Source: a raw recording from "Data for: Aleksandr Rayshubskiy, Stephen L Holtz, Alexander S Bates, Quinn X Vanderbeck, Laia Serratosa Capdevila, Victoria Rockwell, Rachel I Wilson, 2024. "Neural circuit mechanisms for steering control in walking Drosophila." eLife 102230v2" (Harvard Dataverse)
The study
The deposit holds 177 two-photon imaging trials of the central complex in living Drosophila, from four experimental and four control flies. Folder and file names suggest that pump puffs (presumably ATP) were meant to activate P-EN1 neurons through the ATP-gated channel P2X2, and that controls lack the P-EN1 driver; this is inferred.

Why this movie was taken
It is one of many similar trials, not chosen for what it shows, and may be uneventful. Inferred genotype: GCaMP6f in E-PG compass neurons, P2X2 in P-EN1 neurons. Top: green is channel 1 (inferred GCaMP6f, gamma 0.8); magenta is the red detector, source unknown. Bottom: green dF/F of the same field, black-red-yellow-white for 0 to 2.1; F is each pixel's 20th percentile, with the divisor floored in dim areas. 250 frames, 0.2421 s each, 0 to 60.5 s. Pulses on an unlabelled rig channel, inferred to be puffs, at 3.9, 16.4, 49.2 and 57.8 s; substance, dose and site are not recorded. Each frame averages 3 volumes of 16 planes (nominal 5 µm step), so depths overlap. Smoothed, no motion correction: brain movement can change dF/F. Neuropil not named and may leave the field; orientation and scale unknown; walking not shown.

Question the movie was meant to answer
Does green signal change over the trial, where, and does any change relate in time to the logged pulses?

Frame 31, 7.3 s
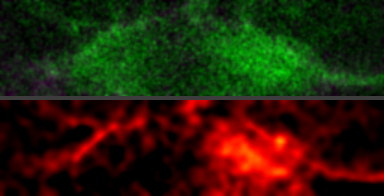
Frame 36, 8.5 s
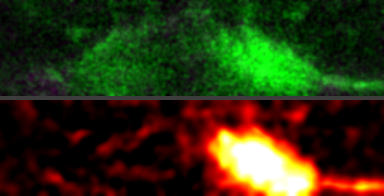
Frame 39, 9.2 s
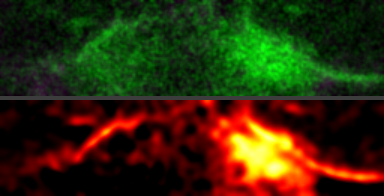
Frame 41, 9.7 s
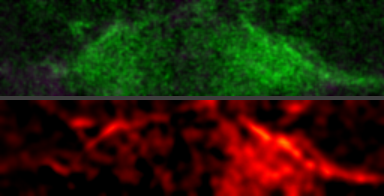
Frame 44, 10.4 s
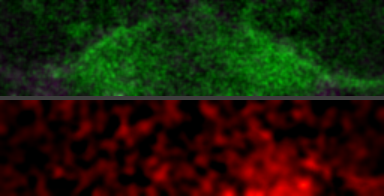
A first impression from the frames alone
Four pulses each put the E-PG bump at one fixed site, whatever the compass was doing before. Seen: intense midline GCaMP6f and dF/F at 5.1, 17.3, 50.1-50.5 and 58.6 s, within about a second of every logged pulse, at nearly the same place. The starting states differed: original lobe active, opposite lobe weakly active, nearly quiet, original lobe strongly active. Known: natural P-EN input rotates the bump relative to where it is, whereas a fixed ATP puff drives the same cells each time. Inference: the puff probably writes in an absolute position, as in an attractor pinned by local input, rather than adding a constant rotation. The study design anticipates this, so the interest lies in its independence from prior state.

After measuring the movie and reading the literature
Each puff sends the compass to one spot
In this fly, all four chemical puffs briefly drew the visible activity of the internal compass to the same place from different starting states, a tendency that the study's authors already report.

Two tests could not be run. The bottom of the ring is outside the view, so the bump's true angle is unknown; and the pipette was not moved. 'Same place' below means the visible centroid.

The fly's compass is a ring of E-PG neurons with one bump of activity marking heading. PEN1 neurons normally push it round as the fly turns. Does a puff that excites PEN1 cells add a turn, or draw the bump to one place?

Here it draws activity to one place. Midline signal rises 0.30-0.46 s after four of four pulses and reaches that size at no other time. Starts differed, though only pulse 4 met a strong bump. The centroid spread was 55 px before and 2.9 px after, against 38 px for shifted pulse trains (p = 0.004). Brain movement does not explain it: midline signal does not follow the shifts (r = -0.07). Averaging and projection treat all frames alike and cannot produce locking to the pulses.

The effect clusters in the other three driver movies: six of six and four of four pulses in fly 17, but only three of six in fly 19. One driver-free control gives three of ten, as expected by chance.

The simplest account is that a fixed pipette excites the same PEN1 cells each time, which drive the same E-PG sector. That cause is inferred from the paper's Methods. Whether the ring then suppresses the old bump is open: the right lobe fell quickly after pulse 4, but that is one event. 'Writes in an absolute position' holds for a second or two. The activity then moves left after pulses 2 and 4, while the right lobe lights about 4 s after pulse 1. This agrees with the compensatory turns reported by the authors, but walking is not shown.

Against the reading: starting and landing positions correlate at 0.87 in this movie, on four points spanning 8 px at landing, with 0.06-0.26 in the other driver movies. Fly 19 is loose. A modest difference in angle outside the view is not excluded.

The finding is real but already stated. The source Methods say 'the bump tended to jump to the same location in every trial', and puffs were timed by hand to exploit it, so starts were partly chosen to be far from the landing place. The paper reports few jumps in controls. Green and colleagues' earlier work, cited there for the method, could not be opened. What is added is a count and a scatter from four driver movies, a small confirmation.

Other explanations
1. Puff-induced brain movement bringing bright tissue into view: about 3%. Against: comparable or larger shifts without a pulse leave the midline flat.
2. Constant rotation added to current phase: about 5%. Against: starts on opposite sides end at the same x. For: pre and post x correlate at 0.87 in this movie, but with n = 4 and a post range of 8 px, and the other driver movies give 0.06-0.26; true angles are cut off.
3. Spontaneous bump passage: about 1%. Against: shifted-train p = 0.003-0.012 here.
4. ATP or pressure acting without PEN1 expression: about 3%. Against: control at chance, place p = 0.86, amplitude p = 0.41, and Figure 4B text. One control movie only.
5. Out-of-view peaks differing by a modest angle between pulses: about 25% as a refinement, not excluded. Fly 19 is looser (SD 15.5 px, 3 of 6 near the median).
6. Local excitation added without moving the bump, the old one fading by itself: about 40% as to mechanism; 3 of 4 pulses met little or no bump.

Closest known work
PMC12279373 (source paper, opened): same experiment, and states in words that the bump tends to jump to the same location in every trial. Left as new: only numbers for landing scatter in a few movies.
PMC7688015 (Green et al. 2019; not openable): cited by the source paper for PEN1 stimulation, bump jumps and compensatory turns; its handling of landing place not verified.
PMC6320684 (Green et al. 2017; not openable): lead from memory on P-EN stimulation repositioning E-PG phase; not verified.
PMC5440168 (Turner-Evans et al. 2017; passages opened): optogenetic P-EN activation evokes E-PG calcium in ex vivo brains; no landing place in passages read.
PMC10881397 (passages opened): ATP on P2X2-expressing PFL2 bridge neurons changes turning; different cells.

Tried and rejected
Brain movement as cause: registered on both flanks and rechecked; rejected. The first sign of the shift correction worsened alignment (0.875 against 0.907 raw) and the other improved it (0.928), so the latter was used. No-pulse movie as a negative: profile dominated by full-field flicker, not used. Ring-angle unwrapping not done because the bottom of the ring is cut off. A field cut at the bottom could itself narrow centroid scatter, so shifted pulse trains and a control were put through the same measure: null SD 38 px here, control SD 56.5 px. Projection, 3-volume averaging and the 20th-percentile baseline apply to all frames equally and cannot create pulse locking, but they blur depth and can make dim starts look silent. Searches gave no other paper on landing place.

